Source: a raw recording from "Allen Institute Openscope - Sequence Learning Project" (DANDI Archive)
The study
Head-fixed mice on a running wheel passively watch three 2 s natural movie clips (A, B, C) while two-photon microscopy images four visual cortical areas at two depths each. Random-order sessions come before and after training sessions in the fixed order A-B-C. The study asks whether cortical neurons come to predict a learned sequence, and whether any such prediction is common to several areas.

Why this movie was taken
It is one routine excerpt of many, not chosen for what it shows. Training session, repeats 215-225 of 500, 22 min in, after two earlier training sessions. Awake male mouse 684475, 107 days old, Cux2-CreERT2;Camk2a-tTA;Ai93: GCaMP6f in upper-layer excitatory neurons brightens when a cell fires. Primary visual cortex, 170 µm deep. Left: fluorescence, fixed contrast. Right: same field as dF/F against each pixel's median in this clip, black 0% to white +37%, extra smoothing, dim pixels damped; flickering speckle is noise. Clip 0 to 59.26 s, 142 frames about 0.42 s apart, each averaging 4 raw frames; 1.21 µm pixels. Motion-corrected by the authors. Stimuli run back to back: A from 0.8 s, B from 2.8 s, C from 4.8 s, then every 6 s. Recorded running speed is 0 throughout. Brief events are blurred; steady activity is hidden in dF/F.

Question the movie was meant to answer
Which cells, if any, change brightness during the repeated sequence, when, and is there any consistent relation to the clips?

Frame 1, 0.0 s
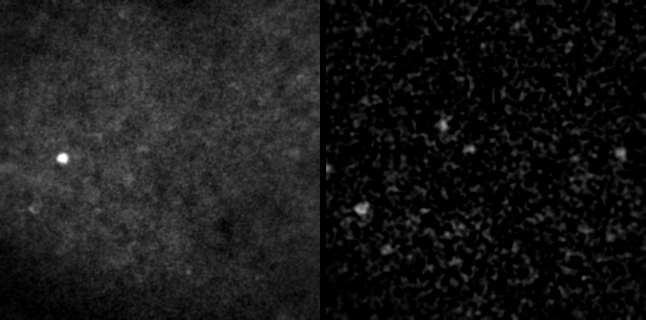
The tissue is layer 2/3 of primary visual cortex, where excitatory pyramidal neurons receive thalamic and layer 4 drive, local recurrent input and feedback from higher areas. When one of these cells spikes, calcium enters through voltage-gated channels and binds GCaMP6f. The fluorescence rises within tens of milliseconds and decays over several hundred, so each frame reports recent firing rather than single spikes. Upper-layer cells generally fire sparsely and prefer particular image features. A cell driven by one clip should therefore return every 6 s, while a learned prediction might appear before its clip.

The mouse is stationary, and this frame falls late in clip C of the preceding repeat, before A begins at 0.8 s. Most of the population is quiet, leaving a diffuse glow that is probably mostly neuropil and out-of-focus cells. A handful of soma-sized spots stand above their own medians. The clearest is a faint, ring-like cell about 70 µm from the very bright soma, its outline fitting GCaMP kept out of the nucleus. The very bright soma shows no dF/F signal, so it is near its usual level; it may be tonically active or simply overloaded with indicator. One frame cannot tie any of these cells to C, since spontaneous firing would look the same.

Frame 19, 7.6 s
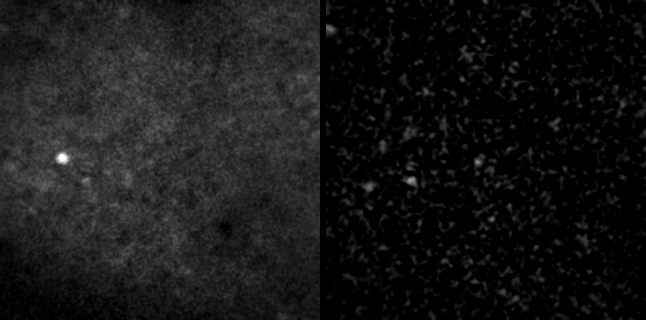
Layer 2/3 neurons fire in a short relay through clip C, each at its own moment, with only scattered activity in A and B. A central neuron is strongly bright at 4.6 s, with a cell near the field's edge weakly raised. That average extends at most 0.2 s past C's onset at 4.8 s, so the firing probably began around the change from B to C. As it dims, a neuron across the field fires at 5.5 s, 0.7 s into C. The ring-like cell follows at 5.9 s, and at 6.3 s a second soma and a cell cut by the field's edge join it. All three were raised at 0.0 to 0.4 s, at nearly the same point in the previous C. By 7.6 s, in A, these signals have gone, as GCaMP6f decay after brief firing would allow.

Different cells probably prefer different moments of C, so the group would follow its changing content. Outside C, a cell just below the very bright soma fires at 3.4 s, 0.6 s into B, and another neuron at 7.1 s, 0.3 s into A. Two passes of C cannot exclude coincidence, and frame averaging blurs the timing around C's onset.

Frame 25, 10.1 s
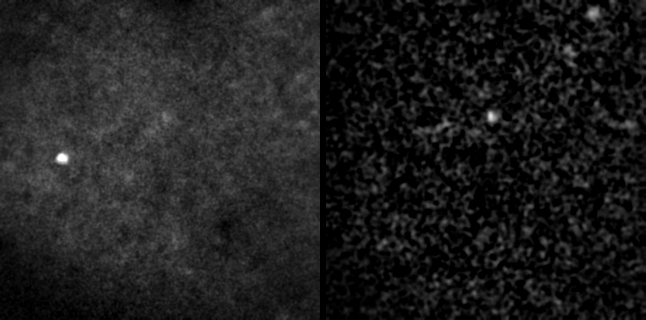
Activity is not confined to clip C: different layer 2/3 cells fire briefly one after another through late A and into B. A neuron near the middle of the field is strongly bright at 8.0 s, 1.2 s into A, but back at baseline by 8.4 s, as expected of a short spike burst. No cell clearly responds at 8.8 s, as B begins. A cell just below the very bright soma then rises at 9.2 s, peaks at 9.7 s and is gone by 10.1 s, so it probably fired over more than one frame. The same cell fired at 3.4 to 3.8 s, at nearly the same point of the previous B, the first hint of B drive. At 10.1 s a soma beside the first neuron's position is active, about half a cell width away and so possibly a neighbour, along with a cell near the field's edge.

The 8.0 s neuron has no match in the previous A, so it may be spontaneous or unreliable. If these cells are stimulus-driven they should return near 14.0 s and 15.2 to 16.1 s. The slight field-wide dF/F rise from 9.7 s is probably neuropil activity, although a small focus shift is possible.

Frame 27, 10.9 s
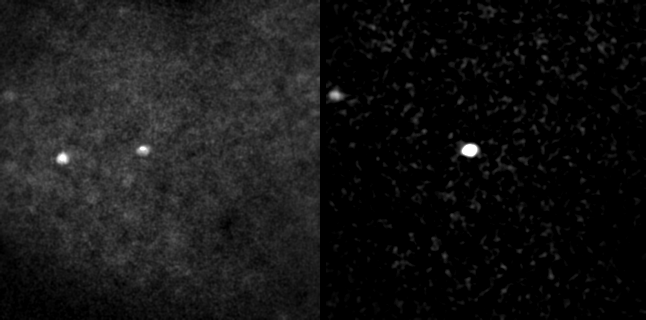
A layer 2/3 neuron fires strongly across the change from clip B to clip C. Its soma is not distinct at 10.1 s, stands out by 10.5 s, late in B, and is brighter still at 10.9 s, just after C begins at 10.8 s. It is the central neuron of 4.6 to 5.0 s, back at the same point of the sequence, and the edge cell that rose weakly then does so again. The continued rise suggests repeated spikes loading GCaMP6f with calcium faster than it clears. The 10.5 s average extends at most about 0.1 s past C's onset. Cortical delay and the indicator's rise leave little time for C to produce so large a signal, so late B content or anticipation is likelier than C's first image. A fixed order cannot separate B drive from prediction.

The soma active at 10.1 s is at or near baseline by 10.5 s. The field-wide rise reverses by 10.9 s, probably as neuropil quiets. Focus alone is unlikely to explain the strong neuron, since the very bright soma changes little.

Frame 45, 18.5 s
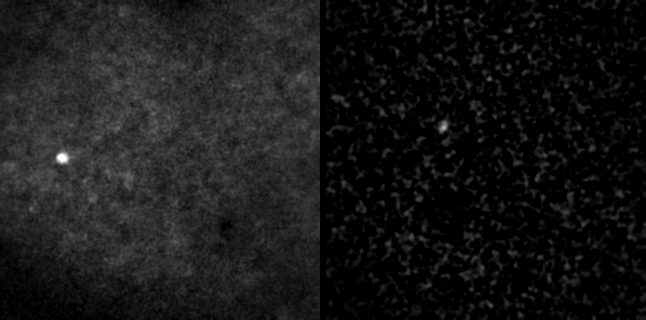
The case for clip C strengthens, because three layer 2/3 responses return in order in two further parts of C. The neuron across the field that fired at 5.5 s is bright at 11.3 to 11.8 s and again at 17.2 to 17.7 s, each time 0.4 to 1.0 s into C. At 12.2 s, 1.4 s into C, the ring-like cell fires strongly, and at 18.1 s, 1.3 s into C, it returns more weakly. Its companion of 6.3 s is faintly active at 18.1 to 18.5 s. Such changes of strength on a fixed schedule are known in layer 2/3: neurons answer a repeated movie in precisely timed episodes whose gain varies (PMC8397750).

The B-to-C pair of 10.9 s also returns. At 16.8 s, as C begins, the central neuron and the edge cell are both strongly bright, and both are dimming at 17.2 s. Neither stood out at 16.4 s, so late-B drive, C's onset and anticipation stay open.

In A, a cell cut by the field's edge fires strongly at 13.4 s, 0.6 s in, where it was faint at 7.6 s. The B cell of 3.4 and 9.7 s is quiet on this pass, so it is unreliable.

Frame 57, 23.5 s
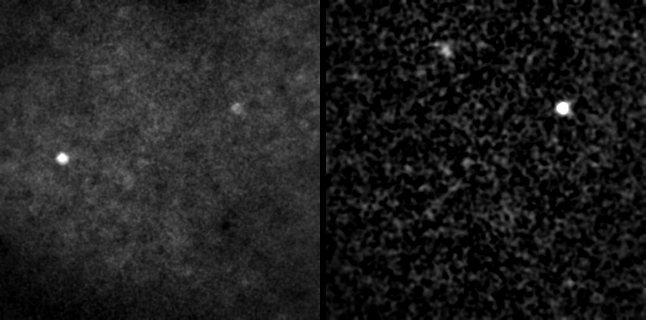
Layer 2/3 stays sparse through A and B, then one pyramidal neuron fires strongly early in C. Its soma is indistinguishable from background at 22.7 s, just before C's onset, but by 23.5 s, 0.7 s into C, it is bright even in raw fluorescence. It is the neuron of 5.5, 11.3 and 17.2 s, now active in four successive passes, so drive by early C content is far likelier than spontaneous firing. A weaker soma that joined it on the earlier passes does so again.

The B-to-C central neuron skips this pass: no soma is strongly active at 22.7 s, and the edge cell leaves only a trace. Its failure while the early-C neuron responds suggests separate control of the two groups.

At 18.9 to 19.3 s, early in A, a cell toward the field's edge fires with several weaker ones. That cell and a weak companion were also raised at 1.3 and 13.0 to 13.4 s, so A content probably drives them unreliably. B recruits only a faint soma at 21.9 s and a weak one at 22.3 s.

The field-wide dF/F rise at 23.5 s recalls the one in B; neuropil activity is the likelier cause, though a focus shift remains possible.

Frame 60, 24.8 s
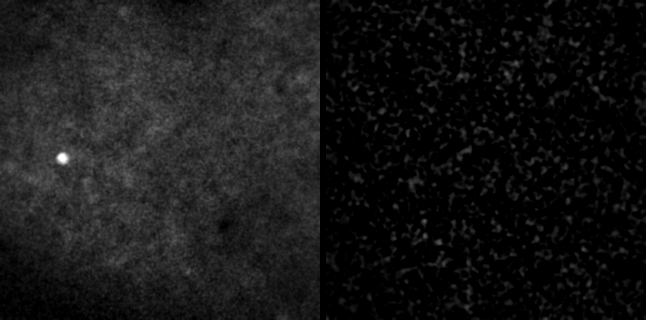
Firing in layer 2/3 passes through several neurons during C, then stops as C gives way to A. The strongly active neuron of 23.5 s has almost faded by 24.0 s, leaving a weak trace at the same spot. Calcium clearance that fast suggests a brief burst, with little firing afterwards.

Other pyramidal cells respond weakly in mid-C. Two somata below the very bright one and another near the field's edge are raised at 24.0 s and gone by 24.4 s. The fainter of the two lies at the ring-like cell's position, 1.2 s into C, so that cell probably responded weakly rather than skipping the pass. A neuron faint at 24.0 s persists to 24.4 s, 1.6 s into C, when an edge cell and a second soma join it. This second soma is the ring-like cell's companion of 0.4, 6.3 and 18.5 s, so late C again recruits the same cell, though unevenly.

By 24.8 s no soma stands out and the field-wide rise has reversed, probably as neuropil quiets. Nothing here suggests anticipation of A.

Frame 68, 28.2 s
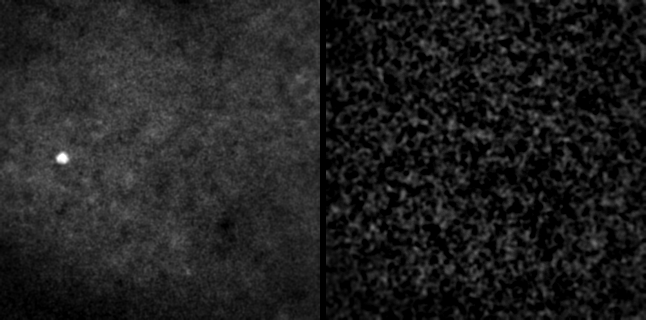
Layer 2/3 stays sparse through this pass of A and B: a few pyramidal cells brighten weakly and briefly, none as strongly as in early C. At 25.2 s, 0.4 s into A, two somata beside the very bright one and another toward the field's edge are raised, then an edge cell at 26.1 s, and none by 26.5 s. The soma toward the edge is the one that fired early in A at 13.4 and 19.3 s, so it now supports weak but repeated A drive. The neuron that fired 1.2 s into A at 8.0 s shows no matching response, which favours spontaneous or unreliable firing.

A central soma is active at 26.9 s, too close to B's onset to assign to either clip. Several weak somata follow at 27.7 s, 0.9 s into B, when the field-wide dF/F also rises. That matches the phase of the 9.7 s rise, but a similar one occurred in C; neuropil activity is the likelier cause. A faint patch below the very bright soma may be the 9.7 s cell returning.

At 28.2 s, 0.6 s before C, no soma is strongly active; the late-B window of 10.5 s is still to come.

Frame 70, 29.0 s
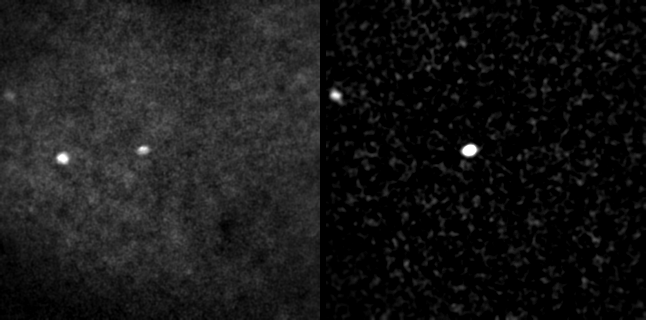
A layer 2/3 pyramidal neuron fires strongly around the change from B to C, the clearest evidence yet for a response tied to this point in the sequence. Its soma is indistinct at 28.2 s, strongly bright by 28.6 s and still bright at 29.0 s, 0.2 s into C. An edge cell begins weakly at 28.6 s and strengthens by 29.0 s. They are the pair of 4.6, 10.5 and 16.8 s, at the same two positions, so the pair has now fired at four of the five B-to-C changes seen, failing only near 22.8 s.

The sustained GCaMP6f signal suggests a burst of spikes. The edge cell's later growth could reflect later or continuing firing, and shared input or local connections could link the two.

Late-B drive, C's onset and learned anticipation all remain possible, because the 28.6 s average may run up to 0.2 s into C, but so large a signal that early favours firing that began at or before the change.

The field-wide dF/F falls as these cells brighten, so their firing is selective.

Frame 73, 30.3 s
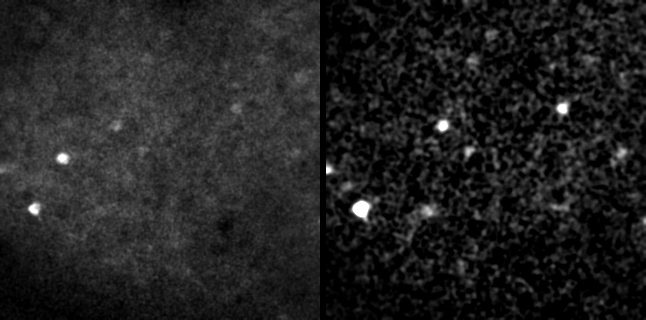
Different layer 2/3 neurons fire in turn as clip C unfolds, so the population probably follows its changing content. The strong neuron of 29.0 s dims sharply by 29.4 s and nearly reaches baseline by 29.8 s, which fits a burst that had ended. A soma across the field brightens at 29.4 s, 0.6 s into C, and stays raised to 30.3 s while dimming, so its calcium clears more slowly or it keeps firing weakly. It is the early-C neuron, now active in five successive passes, and its weaker companion brightens with it.

By 29.8 s a soma below the very bright one fires strongly and is brighter still at 30.3 s; a weaker neighbour is already fading. At 30.3 s, 1.5 s into C, another soma and a cell cut by the field's edge join. This is the ring-like cell of 5.9 and 12.2 s with its companions, after two weaker responses at 18.1 and 24.0 s. Its transient, about 1.5 times baseline, is its largest so far, so the timing is phase-locked while the strength varies.

The field-wide dF/F rises again, this time in C, so it does not belong to one clip alone.

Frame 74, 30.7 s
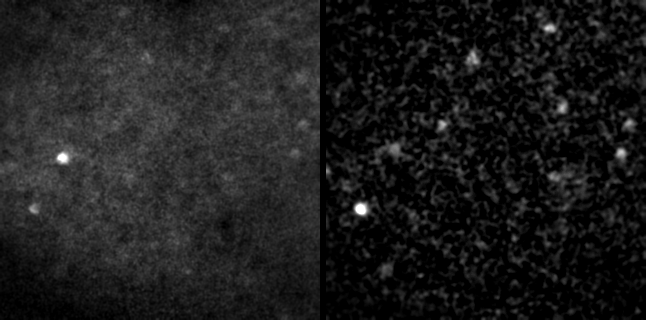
The group of layer 2/3 neurons driven in mid-to-late C falls quiet as the clip ends, and GCaMP6f is now mostly reporting calcium clearance. The strong soma below the very bright one loses most of its raw brightness by 30.7 s, 1.9 s into C, but stays well above its median. Two other somata strong at 30.3 s drop to weak signals, and the cell cut by the field's edge almost disappears. Such large falls within one 0.42 s step fit bursts that have largely stopped, though weak residual firing could slow the last decay. The very bright soma holds steady, so focus shift is an unlikely cause.

A few other pyramidal cells are weakly raised: two near the opposite edge, one slightly brighter than before and its neighbour newly visible, and another farther off. Late C content, spontaneous firing or anticipation of A could explain them, and this average may include A's first moments.

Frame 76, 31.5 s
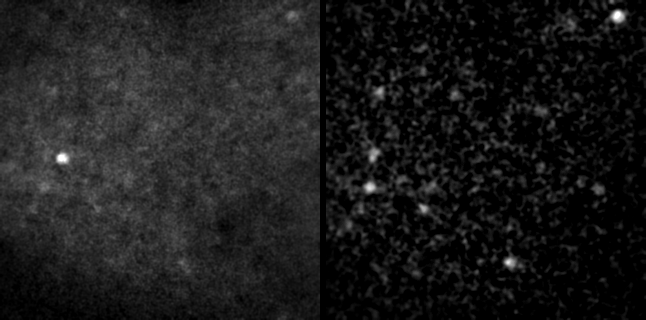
Activity passes to a different set of layer 2/3 neurons as clip A begins, while the C-driven cell finishes clearing its calcium. The strong soma below the very bright one is only a faint patch at 31.1 s, 0.3 s into A, and near baseline by 31.5 s, so it probably stopped firing around the end of C.

At 31.1 s one neuron flashes with a tapering extension, probably a proximal dendrite carrying calcium. It is the cell that fired early in A at 13.4, 19.3 and 25.2 s, and a weak soma seen with it at 1.3, 13.0 and 19.3 s is raised again. These returns favour drive by A's early content over spontaneous firing. A cell cut by the field's edge joins, and a soma already raised at 30.7 s peaks. By 31.5 s these have faded or gone, consistent with short bursts. A corner neuron, weakly active at 19.3 s in A and faint at 31.1 s, is now strongly active.

Several weaker somata also appear at 31.5 s, two of them near the very bright one. One of these was raised at 25.2 s, 0.4 s into A; the other was not.

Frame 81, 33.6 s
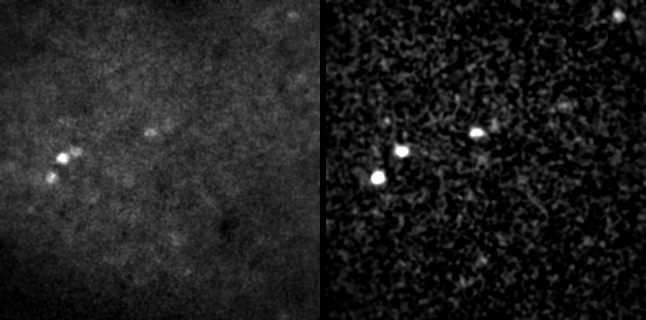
Layer 2/3 falls nearly silent late in clip A, then fires two successive groups of neurons early in B, the richest B response so far. At 31.9 s, 1.1 s into A, a soma below the very bright one strengthens and the corner neuron stays active; by 32.4 s the first is gone and the corner neuron is weak. No soma is strongly active at 32.8 s, as B begins, so nothing visible anticipates B.

At 33.2 s, 0.4 s into B, two neighbouring somata and the corner neuron fire. One of the two neighbours was also weakly active at this phase of B at 9.2 s. By 33.6 s the pair is gone or nearly so and three others are strong: one central, one touching the very bright soma and one just below it. That last cell, a neighbour of the A-active soma, was weaker at 33.2 s. It is the cell that fired at these same phases at 3.4 to 3.8 s and 9.2 to 9.7 s, so after two passes with no response and one with at most a trace, unreliable B drive fits better than spontaneous firing.

The corner neuron's separate bursts in A and B argue against single-clip selectivity.

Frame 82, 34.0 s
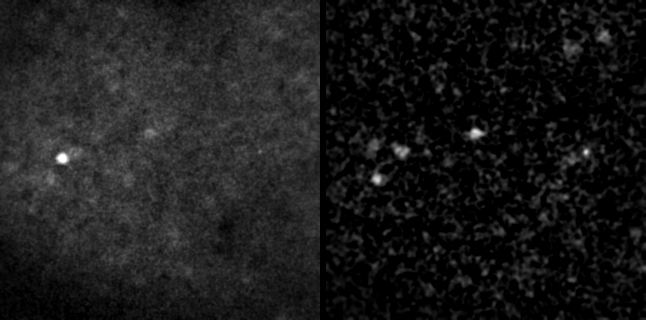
The three layer 2/3 neurons that fired together early in clip B have largely stopped, and their GCaMP6f signal now mainly reports calcium clearance. The central soma, the one touching the very bright soma and the one just below it all fall sharply by 34.0 s, 1.2 s into B, but stay above their medians. Their shared decline fits brief bursts ended by a change in B's content or by local inhibition. The very bright soma stays strong, so focus loss is an unlikely cause.

The lower cell's course resembles its probable earlier B response, which peaked at 9.7 s and was gone by 10.1 s, 1.3 s into B. This modestly supports unreliable B drive, with the lingering signal probably reflecting a larger calcium load this time.

The corner neuron is back at baseline. Two weak patches near it and a small, point-like spot elsewhere are too faint or too small to call responding cells, so no strong new group has taken over in mid-B.

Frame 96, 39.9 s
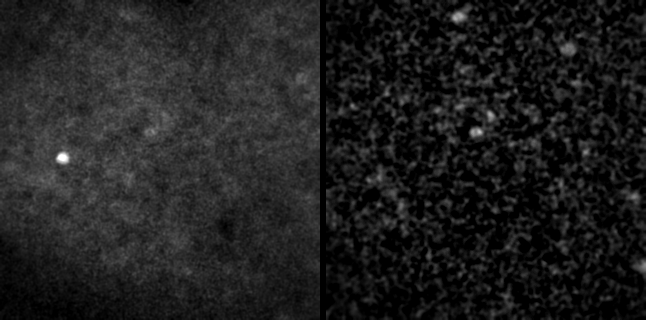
The B-to-C pair of layer 2/3 neurons fires again, then A and B each recruit part of their earlier groups. The central neuron is already raised at 34.5 s, an average extending at most 0.1 s past C's onset, and both it and the edge cell are bright at 34.9 s. V1's delay and the indicator's rise leave almost no time for C to act by then, so late-B drive or anticipation is favoured over C's first image.

The rest of C responds poorly. The early-C neuron is only weakly raised at 35.3 s, and the ring-like cell and its companions show no clear response at 36.1 to 36.6 s, so several C-driven cells weaken together on this pass. At 37.4 s, 0.6 s into A, the edge cell of 13.4 s and two weaker A cells return faintly.

In B, the cell just below the very bright soma fires at 39.5 s, 0.7 s in, a further match in phase with 3.4, 9.7 and 33.6 s. By 39.9 s it leaves a trace, and the central soma of 33.6 to 34.0 s returns weakly beside a neighbour. Field-wide dF/F also rises, as in some earlier B passes and in C.

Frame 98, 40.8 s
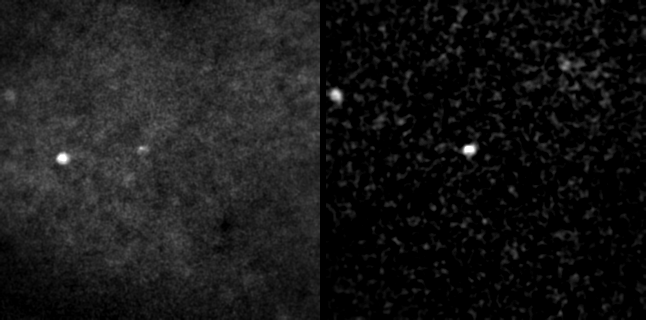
The layer 2/3 pair tied to the B-to-C change fires again, while the early-B response ends. The central soma and its neighbour seen at 39.9 s have returned to or near baseline by 40.3 s, 1.5 s into B, consistent with brief bursts followed by calcium clearance, and only a weak spot beside the very bright soma remains. By 40.8 s, as C begins, one neuron is strongly bright, even in raw fluorescence, and an edge cell has risen with it. Neither stood out at 40.3 s. The strong neuron lies below the fading central soma, so it is a different cell.

They are the pair first seen at 4.6 s, now active at six of seven B-to-C changes and absent or nearly so only near 22.8 s. This makes coincidence very unlikely and suggests shared or linked input. The central neuron's transient is smaller than at 10.9 or 28.6 s, so its timing is steadier than its strength. On this pass the rise falls within the averaging window around C's onset, so it cannot by itself separate late-B drive, C's first image and anticipation. The field-wide rise of 39.9 s has reversed, so it cannot explain their brightening.

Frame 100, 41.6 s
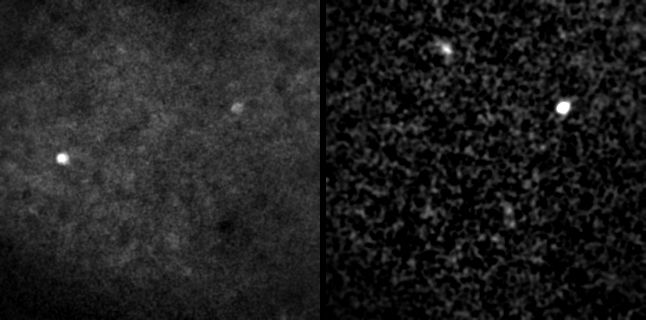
Firing passes from the B-to-C pair to a different layer 2/3 neuron as clip C unfolds. By 41.2 s, 0.4 s into C, the strong neuron of 40.8 s is back near baseline and the edge cell leaves only a trace, so both probably fired a brief burst around the change and then stopped.

Across the field, a soma not visible at 40.8 s is moderately raised at 41.2 s and strongly bright at 41.6 s, even in raw fluorescence. This climb over two frames suggests spikes adding calcium faster than it clears. Because the rise starts after C's onset, early C content is a likelier drive than anticipation. It is the early-C neuron of 5.5, 11.3, 17.2, 23.5 and 29.4 s, and with its weak rise at 35.3 s it has now appeared in seven successive passes. Its full recovery here shows that the poor response of the last pass was temporary.

The weaker soma that accompanied it on most earlier passes joins at 41.6 s amid a field-wide dF/F rise, as at 23.5 s. Neuropil activity could explain that rise, but not the strong cell, which began brightening before it.

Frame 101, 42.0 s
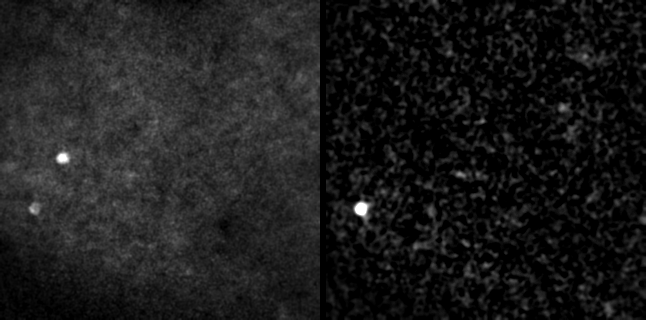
Firing in layer 2/3 moves from the early-C neuron to a mid-C neuron, the same order as in the pass at 29.4 to 29.8 s. The neuron that was strong at 41.6 s leaves only a faint trace by 42.0 s, 1.2 s into C, so its burst has probably ended and most of its calcium has cleared. Its weaker companion is near baseline.

Meanwhile a soma below the very bright one goes from background to strongly bright within one frame. In raw fluorescence it is a ring, as expected when GCaMP6f stays out of the nucleus. It is probably the ring-like cell of 6.3, 12.2 and 29.8 s, all 1.0 to 1.5 s into C. This return, after no response was seen at 36.1 s, strengthens the case for unreliable but phase-locked drive by mid-C content. Its usual companions are not clearly active yet. The field-wide rise has reversed, so the response is selective.

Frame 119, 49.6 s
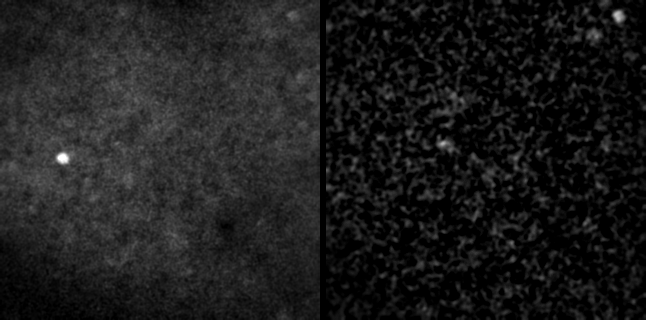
Layer 2/3 passes through weak A and silent B clips, then three C-linked responses fire again in their earlier order. At 42.9 to 43.7 s, early in A, several somata brighten faintly, among them the A cells of 31.1 s and the soma below the very bright one that fired at 31.9 s. The early-B group shows no return between 44.6 and 45.8 s.

At 46.7 s a central neuron and an edge cell are strongly bright, the B-to-C pair on a fourth successive pass. That average may run up to 0.3 s into C, so it cannot separate late-B drive, C's onset and anticipation. The early-C neuron rises at 47.1 s and peaks at 47.5 s, 0.7 s into C. The ring-like cell follows at 47.9 s and holds to 48.3 s, when another soma and a cell cut by the edge join it, its companions of 6.3 and 30.3 s. The repeated order strengthens drive by successive parts of C.

At 49.2 s, 0.4 s into A, three of the weak A cells of 31.1 s return together with the corner neuron, which is still active at 49.6 s. A therefore probably drives this set, though unreliably.

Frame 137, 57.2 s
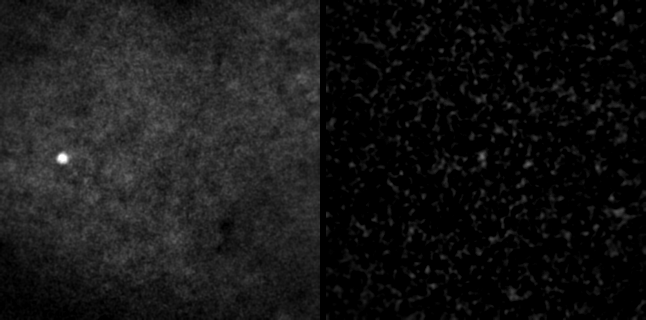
Layer 2/3 passes through another full cycle in which B, the B-to-C change, C and A each bring back familiar cells. All is quiet at 50.9 s as B begins. At 51.3 s, 0.5 s into B, the two neighbouring somata of 33.2 s brighten weakly, and at 51.7 s the cell just below the very bright soma fires, so early B repeats its order of 33.2 to 33.6 s. At 52.1 s an edge cell is strongly bright without a strong match in earlier B passes, while a central soma active at 10.1 s, also 1.3 s into B, returns weakly.

The B-to-C pair follows at 52.5 s, an average extending at most about 0.2 s past C's onset, and is stronger at 53.0 s. The early-C neuron then fires at 53.4 s and dims by 53.8 s, when the ring-like cell is already strong. That cell peaks at 54.2 s with its companion and the cell cut by the edge, and fades through 54.6 s.

The corner neuron fires at 55.5 to 55.9 s, in A, as at 31.5 and 49.6 s, which strengthens unreliable A drive. No soma stands out at 56.7 s, as B begins, and only a trace remains at 57.2 s.

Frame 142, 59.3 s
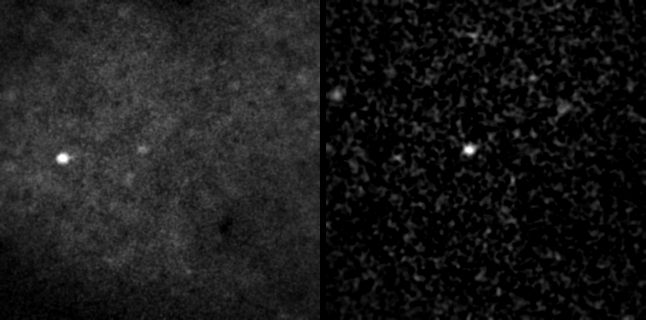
Layer 2/3 closes the clip with familiar responses in order: an early-B neuron, the B-to-C pair, and the first sign of the early-C neuron. At 57.6 s, 0.8 s into B, a soma just below the very bright one brightens, then returns to baseline by 58.0 s, consistent with a brief burst. It is the cell of 3.4, 9.7, 33.6, 39.5 and 51.7 s, so it has clearly responded in six of ten B passes at nearly one phase, which makes unreliable B drive the likeliest cause. Only a weak distant soma follows at 58.0 s, and no soma is strongly active at 58.4 s.

At 58.8 s, as C begins, the central neuron and the edge cell brighten strongly together. By 59.3 s the edge cell is faint and the central neuron much dimmer, so GCaMP6f is mostly reporting calcium clearance after a short burst. This is the pair's ninth appearance at ten B-to-C changes. The early-C neuron's site is faintly raised at 59.3 s, 0.5 s into C, as expected at this phase. Because A-B-C order never varies here, late-B drive and learned anticipation stay unresolved; the random-order sessions could help separate them.

